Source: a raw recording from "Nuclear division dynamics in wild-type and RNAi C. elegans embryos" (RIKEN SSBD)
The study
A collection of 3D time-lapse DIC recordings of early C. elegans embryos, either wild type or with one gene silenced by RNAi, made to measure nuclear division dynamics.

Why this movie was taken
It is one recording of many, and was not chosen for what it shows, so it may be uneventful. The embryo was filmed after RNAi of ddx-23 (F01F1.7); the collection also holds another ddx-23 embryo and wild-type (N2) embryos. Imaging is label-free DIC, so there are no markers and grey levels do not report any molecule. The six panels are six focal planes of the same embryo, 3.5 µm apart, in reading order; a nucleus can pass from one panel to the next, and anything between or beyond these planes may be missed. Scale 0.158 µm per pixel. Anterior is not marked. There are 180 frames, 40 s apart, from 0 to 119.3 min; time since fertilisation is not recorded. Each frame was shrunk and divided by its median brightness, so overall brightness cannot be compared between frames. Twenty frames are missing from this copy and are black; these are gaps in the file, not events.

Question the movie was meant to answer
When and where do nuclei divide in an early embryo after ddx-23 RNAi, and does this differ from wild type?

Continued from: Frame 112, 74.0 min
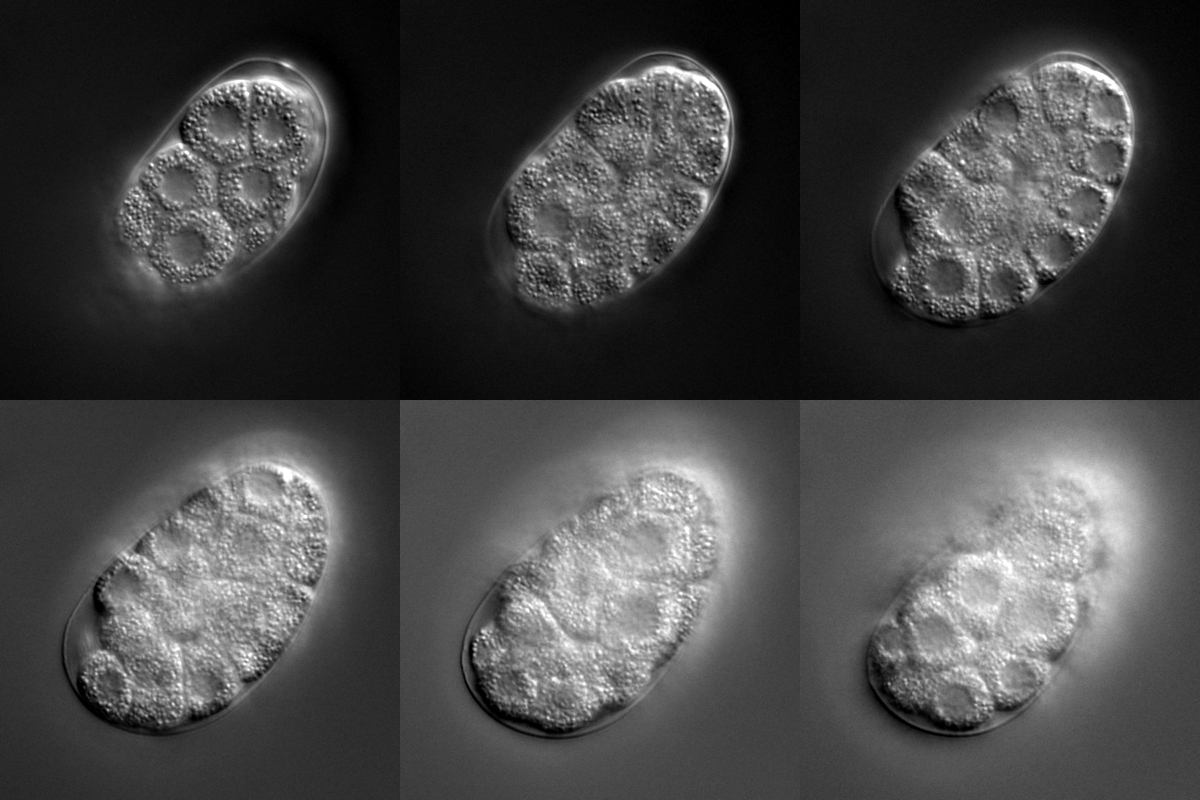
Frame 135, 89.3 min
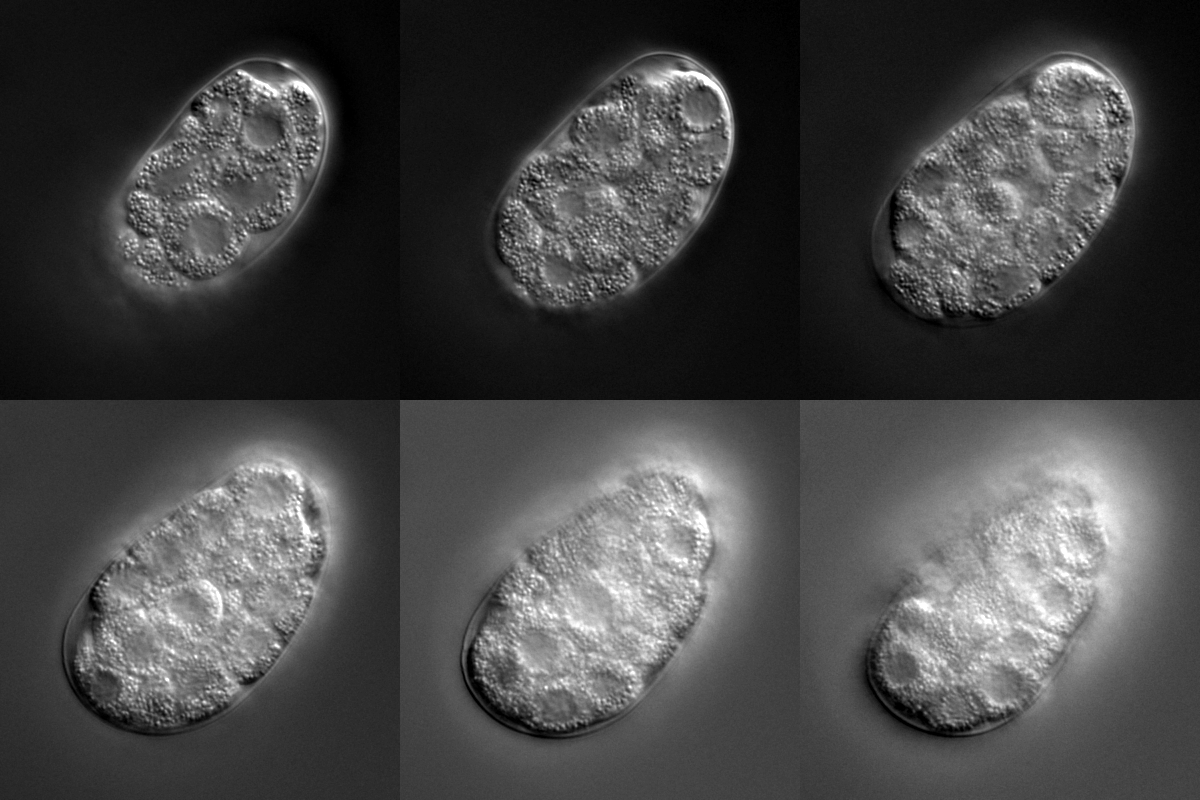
The embryo divides outside the AB lineage first, then the AB cells begin their next mitosis. A large posterior nucleus, round until 79.3 min, is gone by 84.0 min, leaving elongated cytoplasm and a notched surface. New clefts also cross the deepest planes. These are probably C and MS daughters dividing, although lineages cannot be traced.

AB nuclei stay round until about 86.6 min. By 89.3 min several upper ones have given way to irregular smooth areas, probably spindles after envelope breakdown, while others remain bounded. This is roughly 27 min after the last AB breakdown, against 16-17 min before. N2 embryos lengthen at the same step: in three of them the AB waves come 24-25 min apart here. Most of the slowing is therefore normal, and ddx-23 RNAi could account for only a few minutes, if any.

Two large nuclei, side by side in the deepest plane at 78.6-80.0 min, move inward to the fifth plane by 84.0-86.6 min, and the anterior one reaches the fourth by 88.6-89.3 min. Upper AB nuclei keep their plane meanwhile, so focus drift does not explain it. They are probably Ea and Ep, which in wild type start gastrulation at the 26-cell stage by apical actomyosin contraction (PMC3583717); their identity and surface closure are unconfirmed.

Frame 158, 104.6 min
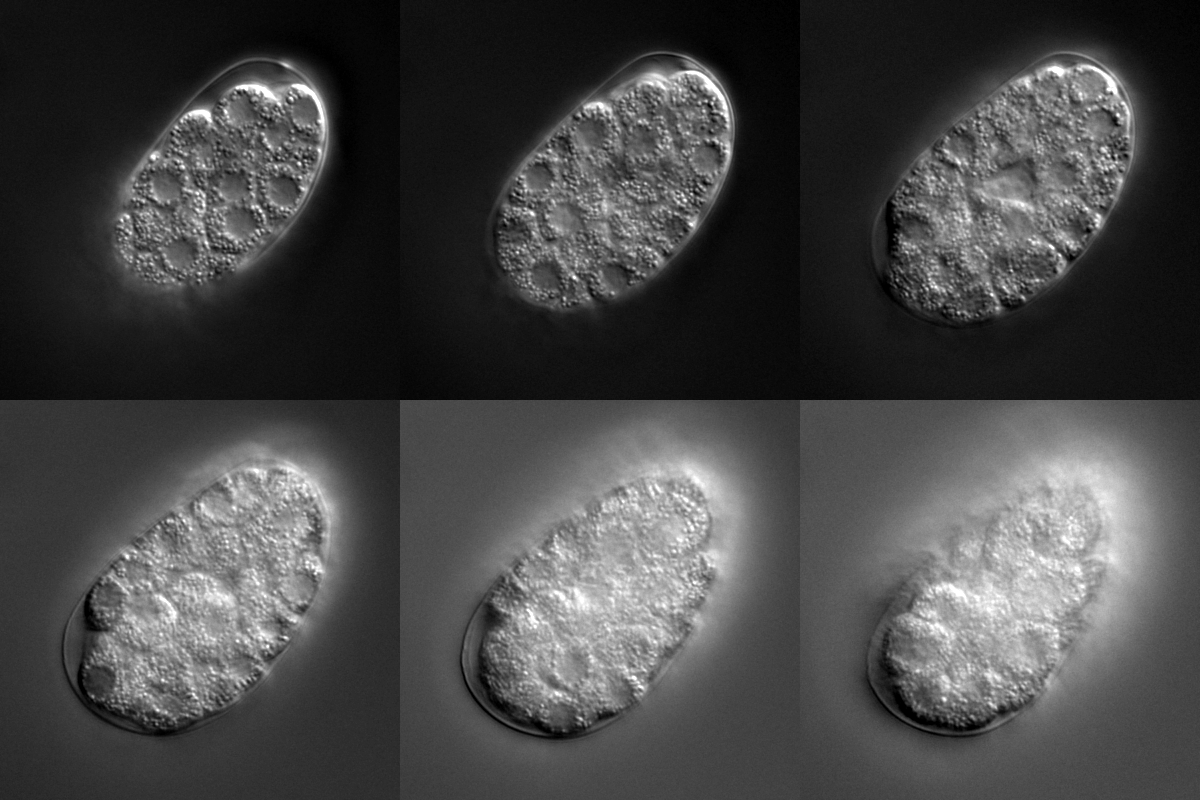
The AB cells finish their round and the embryo's interior cells probably divide next, taking it to roughly 45 cells. The irregular mitotic areas in the upper planes have given way to smaller, rounded nuclei by 92.0-94.6 min. About nine bounded nuclei share the top plane by 104.6 min, consistent with 32 AB cells in interphase, though not all can be counted. Division without growth makes each cell and nucleus smaller.

The more anterior of the two large interior nuclei is sharp at 92.0 min but gone by 93.3 min, and the posterior one is lost by 96.6 min. These are probably Ea and Ep entering mitosis, about 39-43 min after E's envelope broke down. Wild-type Ea and Ep have a similarly extended cycle, about 40-42 min, and also divide after moving inside (PMC4152275). Their interior position supports gastrulation having begun, although surface closure remains unseen.

An angular, granule-free space with bright edges stays near the embryo's centre throughout, still there at 104.6 min. It outlasts the mitoses around it, so it is not a spindle or nucleus; it is more probably a gap between the inner cells, like the small blastocoel known at this stage (PMC3583717).

Anterior and posterior cells draw back from the shell, probably through compaction. ddx-23 RNAi has not stopped division.

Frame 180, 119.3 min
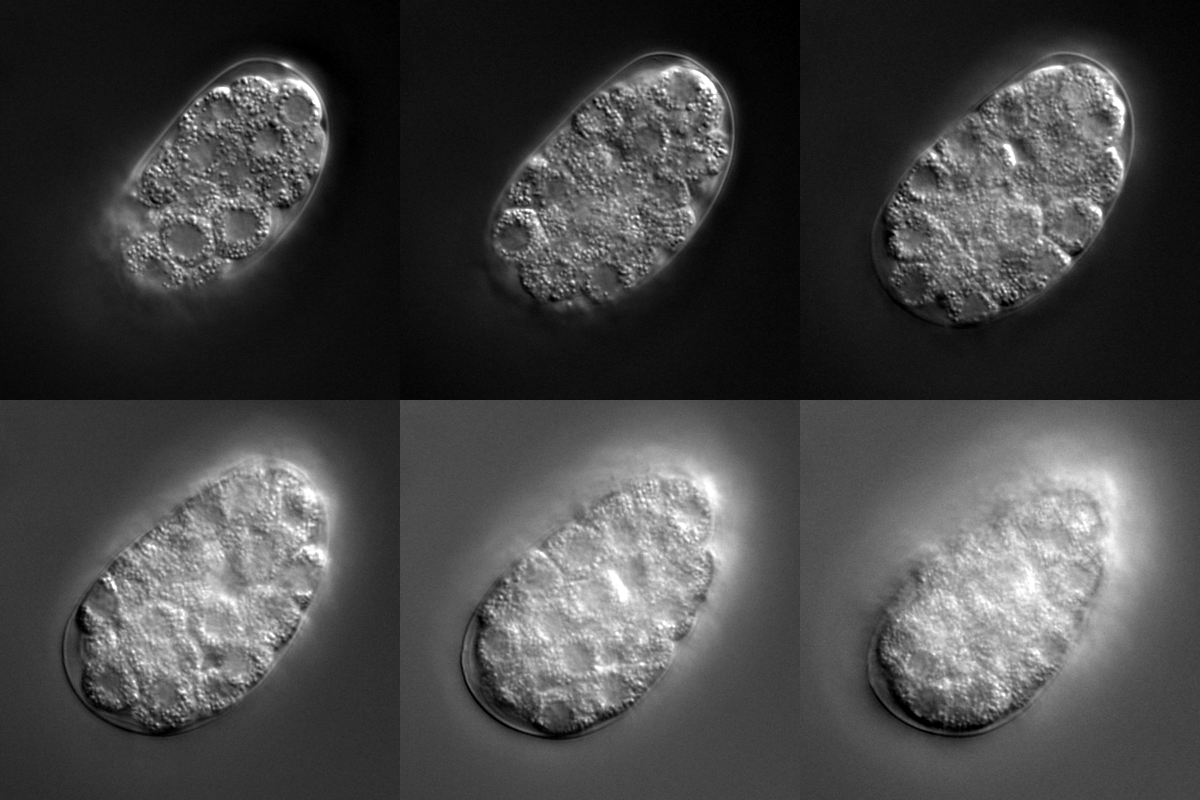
The AB cells enter another mitosis nearly together, while some posterior cells remain in interphase. Their nuclei swell and stay round and sharp until about 114.6 min, then several anterior and mid-embryo ones blur by 116.6 min. By 119.3 min smaller, fainter smooth areas and new surface notches suggest that some cells are dividing or rebuilding nuclei. This comes about 27 min after the last AB breakdown, so the cycle has not slowed further, and it matches the roughly 27 min between the corresponding AB waves in three N2 embryos. Two large nuclei at the posterior of the top plane stay sharply bounded, probably in C descendants, whose cycles are longer in wild type.

Inside, several round nuclei are visible by 116.6 min in the fourth plane, probably including E daughters back in interphase. The cleft in the deepest plane also becomes shallower from 109.3 to 119.3 min. Neighbours may be closing over ingressed cells, although rolling or mitotic shape change could contribute.

ddx-23 RNAi has not stopped division, erased lineage asynchrony or visibly slowed this AB cycle by the movie's end; whether later development is affected is not recorded.

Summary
The early C. elegans embryo divides its cytoplasm without growing, on largely maternal supplies, while polarity gives each lineage its own clock. The zygote furrowed at about 4.0 min into a larger AB and a smaller P1. AB cleaved at 18.0 min and P1 about 2 min later, giving the rhomboid four-cell layout seen at 25.3 min. The AB daughters furrowed at about 32.7-34.0 min, EMS at 36.0 and P2 by 39.3, unequally, leaving a small probable P3. AB rounds followed at about 46-47, 62-65, 87-94 and 116-119 min. MS cleaved at about 54 min, E at 55.3, C at 58.7 and P3 at about 66. In each cycle nuclei swelled, lost their edges as envelopes probably broke down, and re-formed in daughters, while cells rounded, then flattened together and rolled within the shell. Two probable E daughters moved inward from about 80 min and lost their nuclear edges at about 93-97 min, beside a lasting granule-free gap that is probably a small blastocoel. The AB cells were in mitosis again, or just leaving it, when recording ended.

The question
The movie answers it largely, with N2 embryos of the collection for comparison. When and where nuclei divide is clear up to about 24 cells: AB at 18.0 min, P1 at 20.0-20.7, ABa/ABp at 30.0-34.0, EMS at 36.0-37.3, P2 at 38.0-39.3, then four AB cells, MS, E, C, eight AB cells and P3. The order, the unequal P1 and P2 cuts and AB synchrony resemble wild type. Later, AB waves can be timed, but individual lineages are mostly inferred. Timing shows no clear difference from wild type. In the closest N2 embryo the intervals from the zygote's division through the four AB waves that follow were about 14, 14, 15 and 17 min, as here to within a minute. The next AB interval was 28-29 min here, against 24-25 in three N2 embryos and in the other ddx-23 embryo, so a delay of about 4 min is peculiar to this embryo. A fourth N2 embryo ran more slowly and its stages could not be matched. Control waves were timed from bulk movement, not counted nuclei. Temperature is not given and knockdown was not shown, so absence of an effect may mean weak RNAi.

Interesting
1. The AB cycle lengthened in a step: about 14, 14 and 17 min, then 27-29 and 27. N2 embryos show the same step, to 24-25 and then 27 min, so I am fairly sure it is mainly normal. Wild-type cycles lengthen as cells get smaller, mostly in the intermitotic phase (PMC4309120). Whether this embryo's extra 4 min means anything is doubtful; more embryos at a matched temperature, with a histone marker, would test it.

2. Probable E daughters moved inside and entered mitosis 39-43 min after E. Wild-type Ea and Ep cycles last 40-42 min, depend on strong wee-1.1 expression in E, and in mutants without intestinal fate E daughters divide early and do not start gastrulation (PMC4152275). Splicing of early embryonic transcripts may therefore have been adequate, or RNAi incomplete. Moderate confidence; identities are inferred. Lineage tracing with an end-1 reporter, plus measurement of ddx-23 and unspliced RNA, would test this.

3. ABa's upper daughter sank while its sister, and later C, rose (38-44 min), perhaps chiral cortical flow. The opposite movements are fairly secure; their chirality is not. Membrane and myosin imaging in a stack of known handedness, with and without myosin inhibition, would test it.

